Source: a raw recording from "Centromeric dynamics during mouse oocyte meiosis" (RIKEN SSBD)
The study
A collection of confocal time-lapses of mouse oocytes in meiosis, on SUMO, PIAS ligases, Sgo2 and PP2A at centromeres, and on centromeric cohesion. PIAS1 is a SUMO ligase and CENP-C a centromere protein, so the fusion is presumably meant to bring PIAS1 to centromeres; this aim is inferred, not stated.

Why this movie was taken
It is one of several recordings of oocytes expressing mNeonGreen-PIAS1-CENP-C, listed beside others expressing mNeonGreen-CENP-C, probably the comparison without PIAS1. The file name suggests it belongs to Fig. 2A. Green is the PIAS1-CENP-C fusion; magenta is H2B-mCherry (chromosomes). Single fluorescence panel, no transmitted light: maximum projection of 10 planes 2.7 µm apart, so depth is lost and objects may overlap. Field 30 µm, 0.068 µm per pixel. 44 frames about 20.1 min apart, 0 to 862.5 min; 21 are missing and black, so events may fall in gaps. Time 0 is the first frame, whose meiotic stage is not recorded. Smoothed, gamma 0.8, fixed contrast per channel; bleaching uncorrected, so intensity changes need caution. Whole-field jumps are probably microscope re-centring.
Question the movie was meant to answer (inferred): where is the fusion over time, and how do the chromosomes behave in an oocyte expressing it?

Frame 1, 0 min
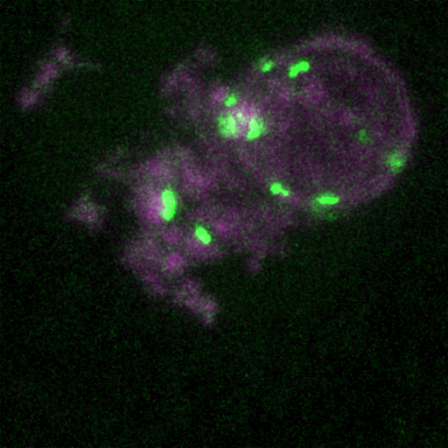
This is a fully grown mouse oocyte, whose 20 bivalents, homologous chromosomes joined by crossovers and cohesin, wait in prophase I. Normally meiotic resumption brings nuclear envelope breakdown, chromosome condensation and spindle assembly. Separase then removes arm cohesin at anaphase I to part the homologues, while Sgo2-PP2A protects centromeric cohesin so sister chromatids stay together until meiosis II. PIAS1-CENP-C presumably places a SUMO ligase at centromeres, testing whether extra SUMOylation there disturbs cohesion, attachment or segregation.

The oocyte still appears to be at the germinal vesicle stage, or only just leaving it: H2B marks diffuse, patchy chromatin rather than compact bivalents. Some of this chromatin forms a thin shell around a dim sphere about 11 µm wide, very probably the nucleolus, which suggests the surrounded-nucleolus state typical of oocytes competent to resume meiosis. The envelope is unlabelled, so its integrity cannot be judged.

The fusion is already concentrated in about ten foci, several along the nucleolar edge and others in the adjoining chromatin. That is far fewer than 40 centromeres, so many are probably clustered, as telocentric mouse centromeres often are in chromocentres, although projection overlap contributes. The broader bars and hazy patches could be such clusters, or fusion spreading beyond the centromere when overexpressed.

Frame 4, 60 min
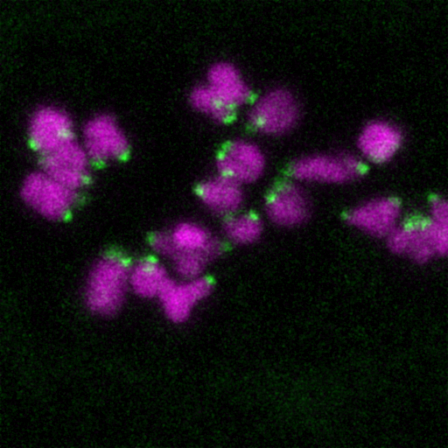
The oocyte has resumed meiosis and reached what looks like early prometaphase I. H2B now marks compact, separate chromosome bodies, most of them probably bivalents, and the chromatin-ringed sphere has gone. Condensin-driven compaction under rising Cdk1 activity probably underlies this, with nucleolar disassembly and nuclear envelope breakdown falling in the unrecorded gap. Compaction alone would make H2B brighter.

The few large fusion clusters have given way to many small foci at chromosome tips, as expected for telocentric centromeres. This supports the earlier idea of clustered centromeres, and the fusion remains largely centromeric. Foci are dimmer, plausibly because clusters dispersed, though loss of fusion or bleaching could contribute.

The bivalents lie scattered, without a metaphase plate. Some have both centromeric signals on one side, while one elongated bivalent has a focus at each end, which could reflect early stretching or simply its crossover position. Several on one flank point their centromeres inward, perhaps toward a forming microtubule mass, which is unlabelled.

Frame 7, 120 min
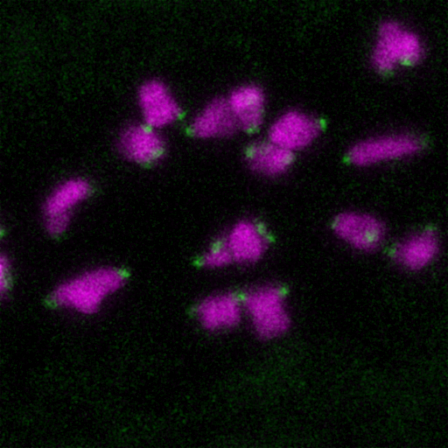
The oocyte is still in prometaphase I, and its bivalents have spread further apart instead of gathering on a plate. In other mouse oocytes, microtubules growing from acentriolar organising centres form a ball that pushes chromosomes to its surface before a bipolar spindle forms. That probably explains the spread here: several outer bivalents keep their centromeres turned inward, and a chromosome-poor space lies among those on one flank. The microtubules are unlabelled, though.

More bivalents are now elongated, with fusion foci at opposite ends, including a bar about 5 µm long. Microtubules may be starting to pull homologous centromeres apart against arm cohesion, but rotation into view or crossover position could give the same shape. No bivalent has clearly split, although bodies at or beyond the field edge prevent a full count.

The fusion remains at chromosome tips, so centromeric targeting persists. Its foci are weaker than at 60 min, through bleaching, defocus or real loss of protein, which these frames cannot separate.

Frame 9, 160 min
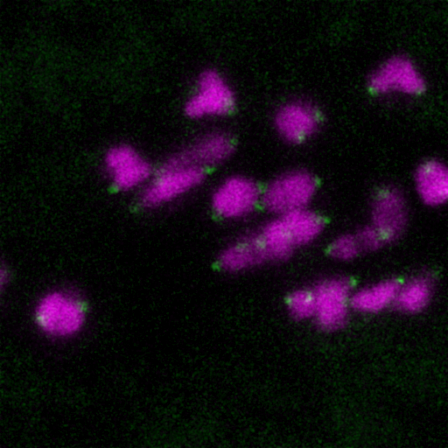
The oocyte remains in prometaphase I, but its bivalents are beginning to share a direction. Several near the middle now lie roughly parallel, and some carry fusion foci at opposite ends. This is what I would expect if a spindle axis were emerging from the microtubule ball and pulling homologous centromeres apart, though the unlabelled spindle makes this a guess. The longest chains are probably neighbouring bivalents overlapping in projection, since they contain additional foci along their length.

Alignment is incomplete: there is no plate, and outlying bivalents remain. One outer bivalent, probably the same one seen at 120 min, has opened into a V, with its two inward-facing foci about 3 µm apart instead of just over 1 µm. Its centromeres may be pulled apart while the arms stay linked, although rotation could mimic this. No homologues have clearly separated.

The fusion still marks chromosome tips, without an obvious further drop in brightness.

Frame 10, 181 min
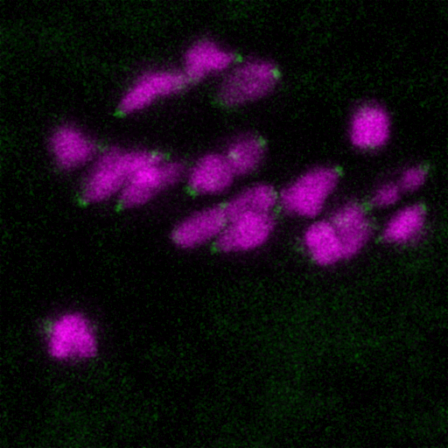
The bivalents are biorienting more widely and starting to congress, though the oocyte is still in prometaphase I. Many now share one tilt and carry fusion foci at opposite ends, so homologous centromeres probably face opposite spindle poles, pulled by microtubules while arm cohesion and crossovers resist. This strengthens the earlier guess of an emerging spindle axis, though partners are hard to assign where bivalents overlap.

Most bivalents have drawn into a loose, broad band, but not a tight plate. Two compact outliers remain, one on each side, probably not yet captured or aligned, or seen end-on.

One slender bivalent has two small lobes joined by faint chromatin, with foci about 5 µm apart at its outer ends. It is probably stretched around a distal crossover, but two small overlapping bodies or early loss of linkage could look similar. No homologue pair has clearly separated. The fusion stays at chromosome tips, but its brightest foci have dimmed by roughly a quarter since 160 min, continuing the decline seen since 60 min.

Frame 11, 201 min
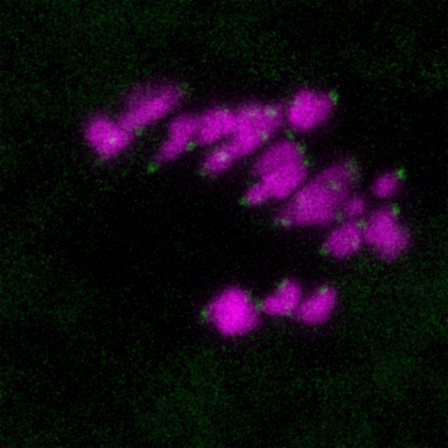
The bivalents are congressing towards a common plate, although the oocyte is still in prometaphase I. The two loose rows have merged into one narrower, curved band about 23 µm long. Most bivalents in it lie steeply across the band, with fusion foci at opposite ends, so homologous centromeres probably face opposite poles of a bipolar spindle. This supports biorientation, with the unlabelled spindle axis crossing the band.

Three bodies remain several micrometres off the band. The bright one has foci on opposite sides, about 4 µm apart. Its two smaller neighbours could be small bivalents or separated homologues, and they may have come from outside the earlier imaged volume, so I cannot trace their origin.

The slender bivalent probably persists: its foci are still about 5 µm apart, but no clear chromatin now joins its lobes. The link may be too thin to see, or already lost. One such pair does not show anaphase. The fusion stays at chromosome tips without a clear brightness change.

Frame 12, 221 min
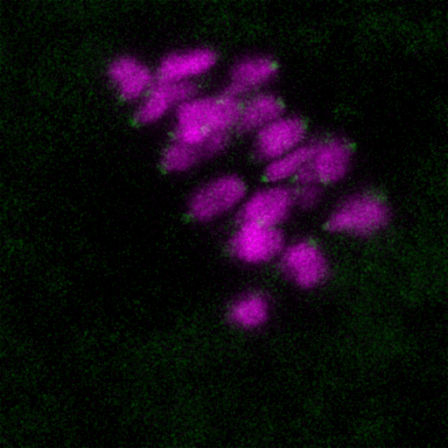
The oocyte is still congressing its bivalents in prometaphase I, and they now form a more compact group, about 20 µm long. The band has turned while most bivalents kept their tilt, so they now lie almost straight across it. Many fusion foci sit along its two long flanks, as expected if homologous centromeres face opposite poles with arm cohesion and crossovers resisting the pull. This strengthens the case for biorientation on a bipolar spindle, although the spindle is unlabelled.

Alignment remains loose: bivalents are staggered over several micrometres along the presumed spindle axis. The off-band group has apparently closed in, its bright member probably now touching the band, while one small body stays apart. That body shows no clear focus, so it could be a small bivalent seen end-on or a single homologue.

The separated lobes of the slender bivalent cannot be traced, leaving its possible loss of linkage unresolved. Anaphase has not begun. The fusion stays at chromosome tips, with some foci fainter, perhaps from depth or bleaching.

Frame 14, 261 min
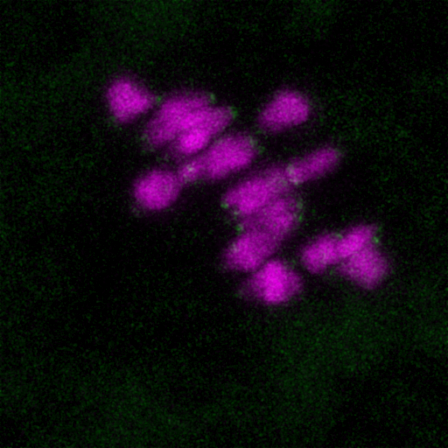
The oocyte is still in prometaphase I, and congression has made little net progress in 40 minutes. The bivalents remain in a loose, staggered band about 20 µm long, and several bodies lie roughly 4 to 5 µm to either side of its midline. In other mouse oocytes, kinetochore attachments take hours to stabilise and bivalents oscillate on the way to the plate, so this alone is not evidence of a PIAS1 effect.

Several central bivalents keep their tilt across the band, with fusion foci near opposite flanks, so biorientation probably persists. Others now look rounder, perhaps because they or the spindle rotated. The small detached body has probably rejoined the group, though the missing frame prevents tracing it.

One slender outer body has fusion signal at its inner end, where it meets the band; it could be a single homologue or an overlapping, poorly oriented bivalent. No coordinated separation marks anaphase. The fusion remains at chromosome tips, with fewer clear foci, perhaps through bleaching or defocus.

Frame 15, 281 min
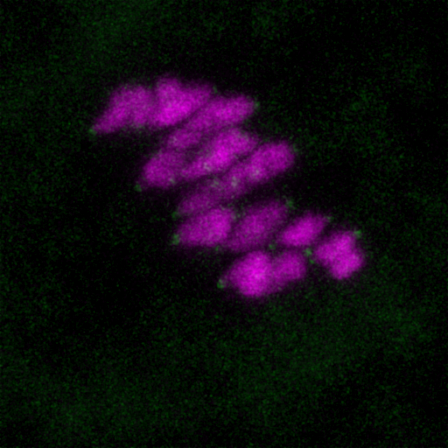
The bivalents have realigned and are probably biorienting more uniformly, though the oocyte is still in prometaphase I. Most now lie as parallel, elongated bodies across a band about 20 µm long, and the bodies that stood off its flanks at 261 min have joined it or moved closer. Fusion foci cap many outward tips on both flanks, as expected if the unlabelled spindle pulls homologous centromeres poleward against arm cohesion. Re-stretching under renewed tension could explain the change from rounder shapes, but rotation of the spindle into the image plane would look similar.

Congression remains incomplete. Central chains reach about 8 to 9 µm and carry foci along their length, so they are probably staggered bivalents overlapping end to end. The slender outer body can no longer be traced, leaving its identity open, and no coordinated separation marks anaphase.

A few more centromeric foci can be made out than at 261 min, probably because of depth or orientation. The brightest ones are no brighter, though, and now have about a quarter of their strength at 60 min, so the slow loss of centromeric signal has not reversed.

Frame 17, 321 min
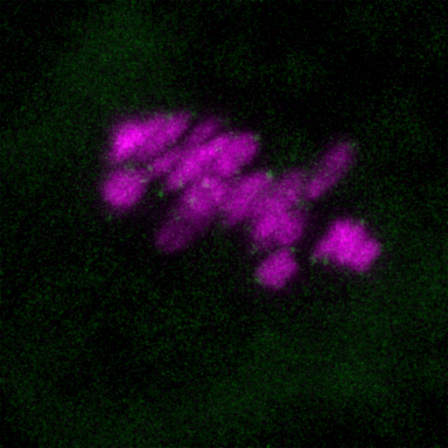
The oocyte remains in prometaphase I, and its bivalents keep shifting along the presumed spindle axis instead of settling on a plate. At 301 min a few chromosome bodies at one end stood apart from the band. By 321 min that end is compact again, though a rounded body still lies just off it, while two faint, slender bars project from opposite flanks elsewhere. Attachments are probably still being made and corrected; tilting of the spindle would contribute to the apparent movement.

The outlying bar is about 5 µm long, with a weak fusion focus at its outer tip and none clear at its inner end. It could be a single telocentric homologue led poleward by its centromere, or an off-centre bivalent whose second focus is too dim to see. The opposite bar shows no clear focus, so I cannot call them separated partners.

Most bivalents remain together, so this is not coordinated anaphase. The fusion still marks some chromosome tips, with fewer clear foci again, perhaps through depth.

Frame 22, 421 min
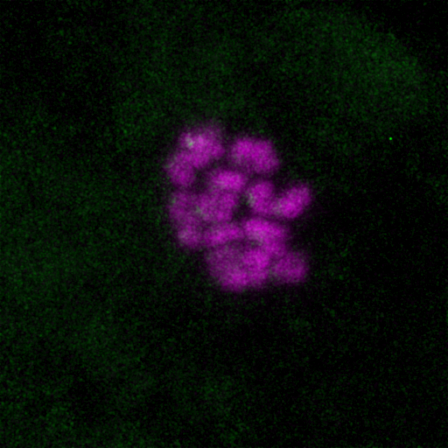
The oocyte has probably carried out anaphase I within the 100-minute gap, and the compact group now in view is probably one daughter set of homologues. The staggered band, about 20 µm long, has given way to a cluster of roughly 10 by 11 µm made of small bodies with gaps between them. Its total H2B signal is only about 60% of that at 321 min, close to what remains when half the chromosomes leave. Separase would then have cut arm cohesin, freeing homologues to move to opposite poles.

The partner set is not seen. It may lie above or below the imaged planes if the unlabelled spindle stands on end to the viewer, so the separation is inferred.

The alternative is a metaphase I plate seen face-on, with long bivalents viewed end-on and their opposite centromeres overlapping. That fits less well: in a sibling oocyte with the same fusion, a face-on plate spread over 15 to 19 µm as well-separated bivalents and kept its full H2B signal. Overlap still prevents a count that would tell 20 bivalents from 20 sister-chromatid pairs.

The fusion persists as a handful of faint foci over the chromatin, as expected if sister centromeres stay paired but too weak to prove it.

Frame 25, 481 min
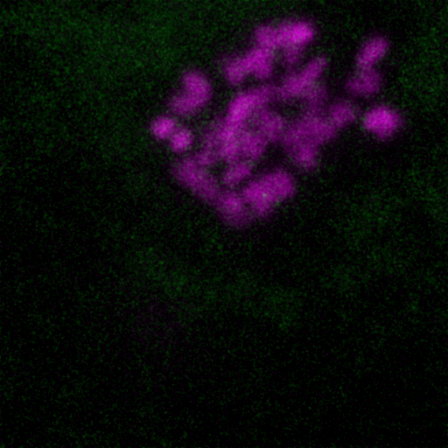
The oocyte has probably passed through interkinesis and is now entering prometaphase II. By 441 min the chromosomes had packed into a nearly round, dense disc about 10 µm across with poorly resolved bodies, held at 461 min with slight loosening. In other mouse oocytes, chromosomes draw closest together and partly decondense at interkinesis for about 40 minutes, then individualise and scatter as prometaphase II begins (PMC6680117). The disc therefore fits one daughter set seen along the spindle axis better than a metaphase I plate, which would be larger.

Between 461 and 481 min the group broke up into separate small rods, spreading over about 17 by 14 µm with bodies detached on both sides. This suits renewed condensation and capture by a reassembling spindle. A very faint, out-of-focus patch of H2B now lies about 15 µm from the group's centre, possibly the edge of the partner set. Anaphase I onset from a face-on metaphase plate is still possible, but two clear sets are not visible. Two small bodies lie side by side at one edge; they could be sister chromatids or homologues.

The fusion still marked about ten or more foci on the disc, but at 481 min almost none stand out, so centromeres cannot settle chromosome identity.

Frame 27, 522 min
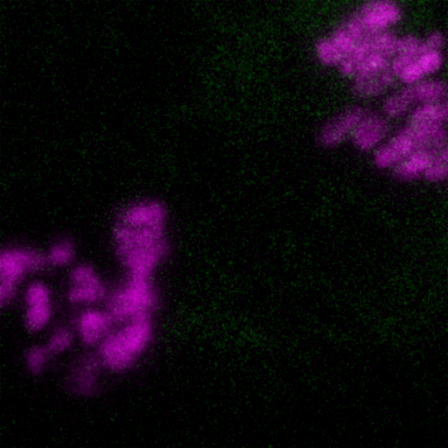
The oocyte has clearly completed anaphase I, and both daughter sets are now in view, with centres about 24 µm apart and no visible chromatin bridge or straggler in the roughly 12 µm gap. Their loose, individual chromosomes suggest that separation happened well before this frame: in sibling oocytes newly parted sets were dense masses, and they broke into single bodies an hour or so later. The spread at 481 min was therefore probably entry into prometaphase II, not anaphase onset, and the earlier disc one daughter set. The separation itself went unrecorded.

One set lies within a haze of fusion protein and is probably the set kept by the oocyte; many of its elongated bodies lie along the line joining the sets. The other has almost no fusion signal in or around it, so it probably sits in the first polar body, although no membrane marker confirms this. It has a dense bar facing its partner and several small, loose bodies on its far side, including paired or two-lobed ones. These could be sister chromatids still joined at centromeres, as Sgo2-PP2A normally ensures, or sisters that separated early. Overlap and cropping at the field edges prevent a count, so equal segregation is unproven.

The fusion shows no distinct centromeric foci now, at most marginal specks on the set within the haze.

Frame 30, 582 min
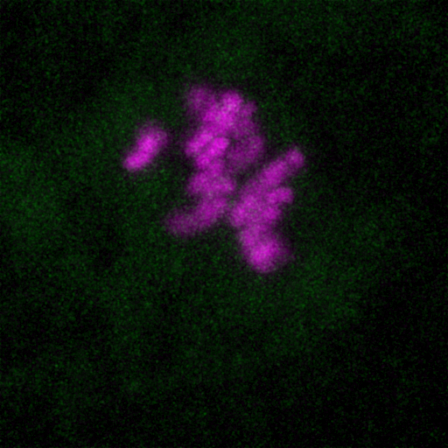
The oocyte is probably in prometaphase II, with one daughter set now in view and gathering into a loose band about 13 µm long. The other set, some 24 µm away at 522 min, is out of the field, so the microscope probably re-centred on the retained set. Normally the oocyte rebuilds a spindle without replicating DNA or fully decondensing, and H2B indeed still marks compact, often parallel rods. The band carries about 60% of the H2B signal of the two partly cropped sets together, so failed cytokinesis with both sets reunited is unlikely, although the gap before this frame hides the path.

Order is incomplete: one rod about 4 µm long lies 4 to 5 µm from the nearest part of the band's midline. It could be an unaligned sister-chromatid pair or a prematurely separated sister, and overlap prevents a count.

The fusion shows a diffuse cytoplasmic haze, brighter than around either set at 522 min, and no clear centromeric foci. The field may now lie deeper in the oocyte's cytoplasm. A persistent haze without foci points towards less fusion being held at centromeres, but small foci could also be lost against it.

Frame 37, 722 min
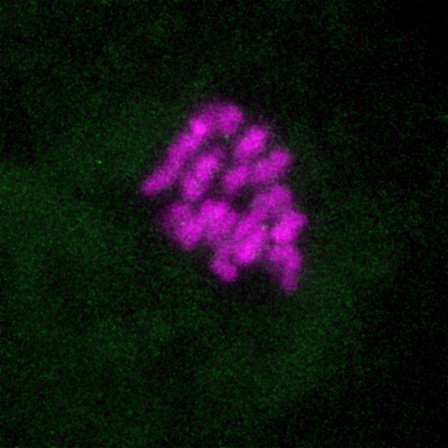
The oocyte is probably still in prometaphase II, or holds a plate seen obliquely, and moves its chromosomes about without settling them into a tight plate. The band had loosened by 662 to 682 min into scattered rods over about 15 by 11 µm, with a small body apart at one end in the later frame. By 722 min they had regrouped into a cluster about 14 by 9 µm with no outlier. Many rods, several 3 to 4 µm long, share one tilt, probably along the unlabelled spindle's axis.

Oocytes normally hold aligned chromosomes at metaphase II until fertilisation. In other mouse oocytes alignment takes about 70 minutes from the start of prometaphase II (PMC6680117), yet this stagger persists about 240 minutes after the chromosomes individualised at 481 min. That could mean slow congression or single chromatids that cannot biorient after premature sister separation. An oblique view of a plate could look similar. Only about 14 bodies are distinguishable, which fits one daughter set, but overlap prevents identifying sister pairs.

The fusion remains hazy; a couple of pale specks over chromatin are too weak to call centromeric foci.

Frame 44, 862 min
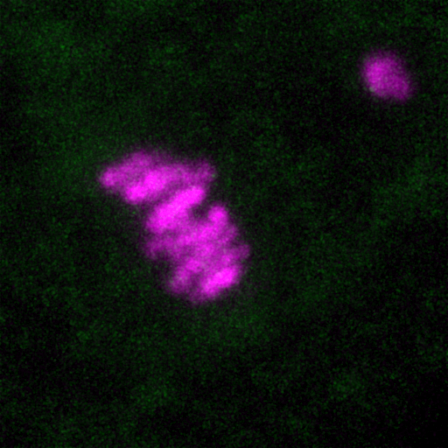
The oocyte probably holds a metaphase II-like plate at the end of the recording, although not a tidy one. At 742 min its chromosomes formed a band of parallel rods, but by 762 min they had opened into a ring about 11 µm across with a chromosome-free centre, and by 862 min they again formed a compact, kinked band about 12 by 6 µm. A plate or belt around the unlabelled spindle, alternately seen edge-on and face-on as it rotates, explains this best. The loose stagger at 722 min was therefore probably partly an oblique view. Most rods lie across the band, with no second split, as expected for an unfertilised oocyte.

A separate chromatin body, about 3 to 4 µm long, now lies some 17 µm from the band's centre. It holds roughly a tenth of the band's H2B signal, so it is not a whole daughter set within view. It could be part of the first polar body's chromatin, the rest lying outside the imaged planes, or one or a few chromosomes displaced from the plate; the 100-minute gap prevents tracing it.

The fusion stays hazy, with only marginal specks on chromatin, so sister cohesion remains unresolved.

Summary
Meiosis I parts homologues by cutting arm cohesin, while Sgo2-PP2A normally protects centromeric cohesin so that sister chromatids stay paired until meiosis II. This oocyte began at or near the germinal vesicle stage, with the fusion concentrated in about ten foci, probably clustered centromeres. By 60 min its chromatin had condensed into scattered bodies, mostly bivalents, with foci at their tips. From 160 to 321 min many bivalents became parallel with foci at opposite ends, suggesting biorientation on an unlabelled spindle, but they stayed staggered. Anaphase I probably fell in the gap between 321 and 421 min, when total H2B in view dropped to about 60%. A dense disc at 441 to 461 min was probably one daughter set in interkinesis, and it broke into single chromosomes at 481 min as prometaphase II began. Both sets, about 24 µm apart, were in view at 522 min, the first direct proof of division. One set was probably followed afterwards: it formed a loose band, then a ring at 762 min and a kinked band at 862 min, probably a rotating metaphase II-like plate. No second division was seen.

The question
This movie answers it partly. The fusion was clearly centromeric early on: large foci at 0 min, tip foci at 60 min. Focus brightness then fell steadily, to about a quarter by 281 to 321 min, before any visible division. About ten or more weak foci remained at 441 to 461 min, and only haze and marginal specks from 481 min. In three CENP-C-only recordings, focus brightness ended at about three quarters of its early value, and here the cytoplasmic haze did not fade, so bleaching alone is an unlikely cause if imaging settings matched. Chromosome behaviour is clearer: condensation (60 min), probable biorientation (181 to 321 min), two sets (522 min) and a late plate-like band (862 min). Bivalents thus separated despite the fusion, but accurate segregation and sister cohesion remain unproven because chromosomes overlap. What PIAS1 changes needs more oocytes than these.

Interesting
1. Centromeric foci faded through prometaphase I while haze remained, in this oocyte and in two siblings with the same fusion, but not in CENP-C-only oocytes. The PIAS1 fusion may be released or degraded at centromeres. Confidence is moderate, because acquisition settings and expression may differ, and the controls never reached anaphase. Photobleaching controls and a ligase-dead fusion, with fixed staining for mNeonGreen and endogenous CENP-C, would test it.

2. All three PIAS1-CENP-C oocytes examined divided by about 520 min, whereas no division was seen in three CENP-C-only recordings lasting 742 to 873 min. PIAS1 may ease a block imposed by extra CENP-C, or speed anaphase. Confidence is low: few oocytes, missing frames and different starting stages. Timing from envelope breakdown in uninjected oocytes, with a checkpoint reporter, would test it.

3. A slender body at 181 min had two lobes, foci about 5 µm apart and a faint link that was not visible at 201 min. It could be a bivalent stretched around a distal crossover, or homologues parting early. Early parting is a low-confidence reading. Faster, finer z-stacks and REC8-stained spreads before anaphase would distinguish them.

4. A chromatin body with about a tenth of the plate's H2B lay some 17 µm from it at 862 min. It may be part of the polar body chromatin or a few displaced chromosomes. A membrane label, a wider field and kinetochore counts on meiosis II spreads would identify it.

